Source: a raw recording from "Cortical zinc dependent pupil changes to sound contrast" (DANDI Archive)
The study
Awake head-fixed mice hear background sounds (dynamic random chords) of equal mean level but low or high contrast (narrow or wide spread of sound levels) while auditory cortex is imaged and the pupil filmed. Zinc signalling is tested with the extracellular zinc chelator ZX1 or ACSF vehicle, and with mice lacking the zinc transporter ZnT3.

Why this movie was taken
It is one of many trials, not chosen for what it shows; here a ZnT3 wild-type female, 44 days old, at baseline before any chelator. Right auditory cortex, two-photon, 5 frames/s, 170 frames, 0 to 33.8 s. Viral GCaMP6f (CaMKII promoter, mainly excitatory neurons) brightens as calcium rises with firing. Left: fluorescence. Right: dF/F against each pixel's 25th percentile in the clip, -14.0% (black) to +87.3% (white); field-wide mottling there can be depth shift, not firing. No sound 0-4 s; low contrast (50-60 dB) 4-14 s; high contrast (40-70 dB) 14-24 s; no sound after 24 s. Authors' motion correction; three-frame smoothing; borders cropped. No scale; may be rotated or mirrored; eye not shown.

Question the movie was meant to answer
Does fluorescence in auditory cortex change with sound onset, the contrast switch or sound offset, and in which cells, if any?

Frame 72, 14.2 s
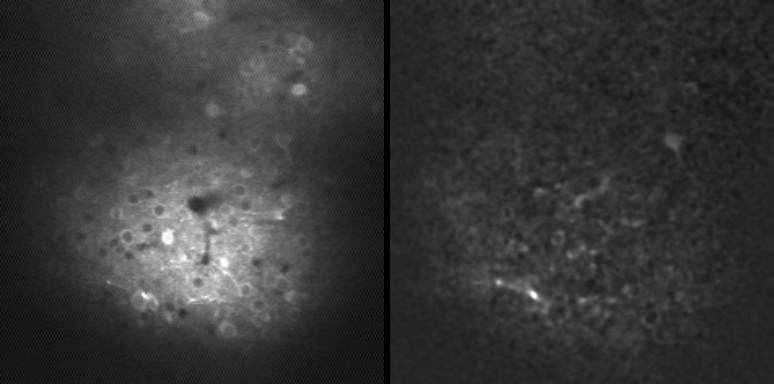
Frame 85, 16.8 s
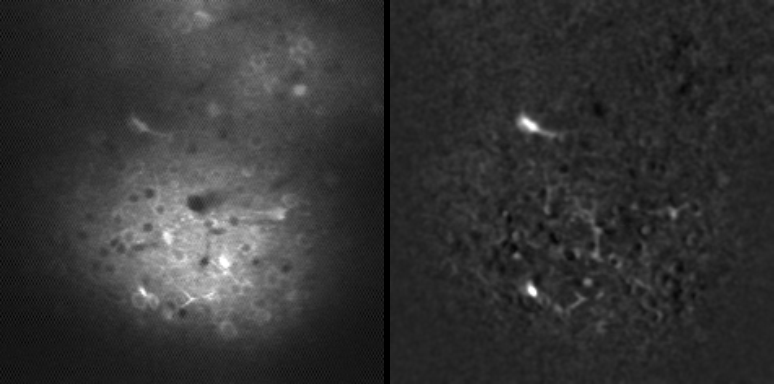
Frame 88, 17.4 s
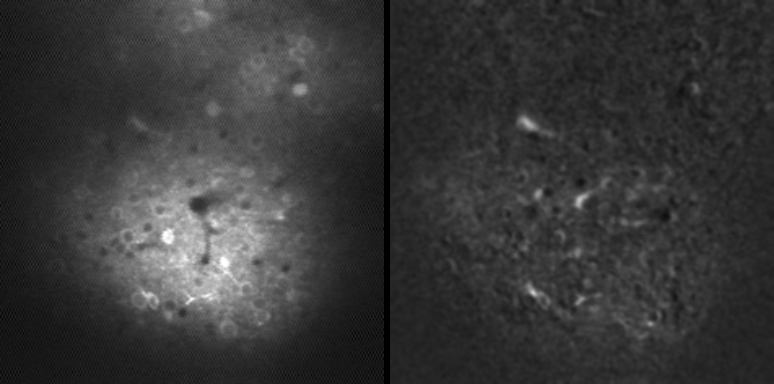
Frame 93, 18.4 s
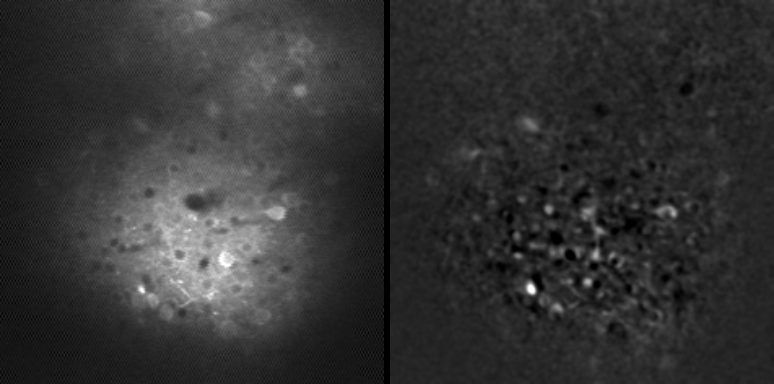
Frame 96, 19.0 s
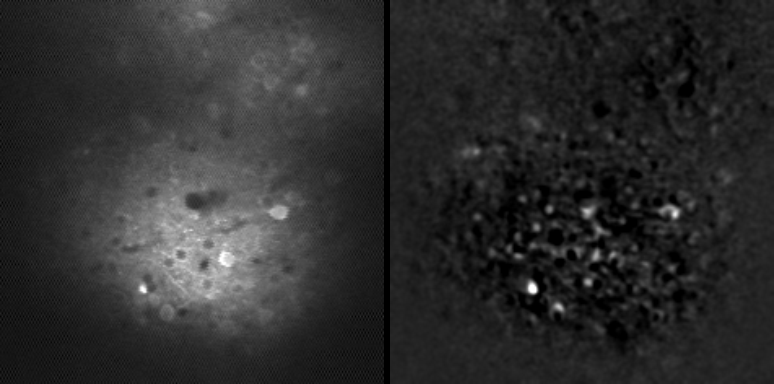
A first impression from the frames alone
One candidate cell whose raised signal roughly spans the high-contrast period, beginning as a beaded process at the switch. Seen: the beaded process that lights at 14.0-14.2 s ends at the same place as the compact spot that stays raised from 14.4 to 16.4 s. The later displacement opens that spot into a crescent-shaped soma (19.4 s). Together they suggest one neuron, with its soma just off plane and a neurite in plane. This place is inconspicuous in dF/F before 14 s, raised in most frames through 24.0 s, weaker near 17.2-17.4 s, fading by 24.2 s and no longer obvious from 25.0 s on. The first 2.4 s come before the large displacement, so focus does not easily explain the start. Inference: this could be a contrast-preferring or strongly driven cell that fires through the louder chords. The later part is heavily confounded by depth, and this is one trial.

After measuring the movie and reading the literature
One neuron brightens while high-contrast sound plays
In one trial, one neuron in a mouse's auditory cortex lit up when the background sound switched to a wider mix of loud and soft tones and brightened in bursts until just before that sound ended; similar spots appeared in two of five other mice, clearly in one and more weakly in the other.

The question is whether a single auditory cortical neuron is driven by high-contrast sound. Three needed tests are missing: other trials of this cell, a z-stack and body video. One available test failed: in the mouse hearing high contrast first, a candidate spot no longer fits the block once displaced frames are removed. Contrast preference is therefore not shown.

What is seen is firm at the start. In this one trial a beaded process and the bright spot it joins rise at the frame of the switch, about 28-29 standard deviations above their earlier level. The plane is still, and neighbours at matched depth change far less. A continuous line links the two, and as the tissue moves the spot slides into a crescent soma and back. One neuron with its soma just off plane is the simplest reading.

The duration holds with limits. A blind boxcar fit on a uniform grid gives start 13.8 and length 10.6 s, r 0.96, unchanged when displaced frames are dropped, r 0.95. But the activity comes in bouts. It dips near 17.4 s in an almost restored plane, rises again at 22.2-22.6 s, and begins to fall at 23.6-23.8 s, before the sound ends. Between 18.2 and about 23 s depth has no match, so firing there is untested.

Chance remains the main rival. Many cells here fire with no relation to sound; I estimate one in seven for a single onset at this switch. Over six movies, 7 of 136 boxcar-like spots fall on the high-contrast block against 1.4 for a uniform grid, but the spots are not independent and one of the seven fails on masking. Two of five other mice support it: AA0310 clearly, with puncta rising at the same frame, and AA0323 after ZX1 more weakly, its end confounded by depth. Two show nothing. The ZX1 example gives no test of zinc.

Pupil size rises only later, so general arousal does not easily explain the start, though a small early movement cannot be excluded. The cause is inferred: louder tones within the wider range may cross this cell's threshold, with no coding of contrast itself. No projection or excerpting was used; smoothing can move onset by one frame but cannot make the plateau.

Strong transients at contrast transitions are already known in mice (PMC10412650), and contrast-tuned cells in marmoset (PMC4977316). What is left as new is an example of sparse bout-like activity through a 10-s block in soma and neurite. The source paper could not be opened. This is a lead worth testing across all trials of these fields in both orders, not a finding.

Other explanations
1. Spontaneous event by chance. For: many unlocked transients (1.9, 15.9, 22.7, 28.5, 31.7, 33.5 s); from about 12 stable-plane onset times I estimate 0.14 for one within 0.2 s of this switch. Against: joint start and length. Across six movies 7 of 136 boxcar-like spots fall on the high-contrast block where a uniform share of the template grid (1.06%) would give 1.4; but spots are not independent, onsets are not uniform, one of the 7 (279) then fails, and two in 261 may be one process. About 0.2.
2. Depth shift. For: correlation falls to 0.34 at 19.8 s and exposes the crescent. Against: plane stable at 14.0-16.4 s; matched depth 654 against 468; masked fit unchanged. Refuted as cause of the start; 0.35 that it creates much of the apparent continuity at 18-22 s, which is untestable here.
3. Arousal or movement driven by the sound change. For: pupil 123-173% from 18 s; field +3.8% at 14 s here; PMC13326863 shows sound-evoked twitches. Against: onset precedes the 2-s-binned pupil rise and the displacement; no body video. About 0.25.
4. Neurite and soma from different cells. For: bead falls by 16.4 s while the spot stays bright. Against: continuous line, same onset, continuous slide. About 0.15.
5. Projection, averaging or excerpting. Whole trial, no projection, dF/F panel not used. The three-frame smoothing can shift onset by one frame but cannot make a 10-s plateau; authors' motion correction leaves depth uncorrected (rival 2). About 0.03 for the start.

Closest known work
Nearest opened: PMC10412650 (passages): mice, chord backgrounds switching contrast after 3 s; Methods exclude responses around transitions so that strong transients do not dominate the model fit. Same: strong neuronal transients at contrast transitions. Differs: spikes, 3-s blocks, no neurites, gain as the measure.
PMC4977316 (passages): says contrast-tuned neurons are relatively common in awake marmoset auditory cortex, citing Barbour and Wang 2003. Differs: primate, spectral contrast, peak at intermediate contrast.
PMC3133688 (passages): ferret; gain adapts to high contrast with median 86 ms. Differs: test-sound gain.
PMC7191518 (passages): reports slight depolarisation in high contrast (-52.39 against -52.62 mV).
PMC6230796 (passages): contrast gain control in mouse, multiunit.
PMC7459331 (passages): sparse bursting cells for learned sounds.
PMC13326863 (passages): sound-evoked movement, for rival 3.
PMC2214813, PMC5876454: listing only, not opened.
Left as new: only this example of sparse, bout-like calcium activity within a 10-s high-contrast block, in soma and neurite together.

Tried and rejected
My first boxcar grid held extra templates at the designed times; it was redone on a uniform grid. My earlier statement that ZX1 movie 270 shows nothing was wrong: on the uniform grid (254,346) fits 13.6/9.8 s, r 0.92, and (182,258) 13.6/9.8 s, r 0.86. The first is a visible ring cell, 572 at 13.4 to 674 at 14.0 s while its surround went 485 to 521; but plane correlation fell 0.98 to 0.95 then and 0.89 to 0.64 at 24 s, so its end is depth-confounded. Movie 261 (160,108), r 0.89, rises from 387 to 477 and returns to 390 at 16.0 s, so it is intermittent. 261 (162,202), r 0.83, may be the same process as (134,204). 279 (274,184) fits 4.0/10.2 s unmasked but 1.4/13.0 s masked, with a depth change at sound onset and a fall before the switch. Event census and step-blob count were dominated by depth shifts; the step count at 14.0 s is matched at 36% of times. The percentile boxcar count stays 1 for blocks starting 12-15 s, so it gives poor timing. It found no spots in 270.

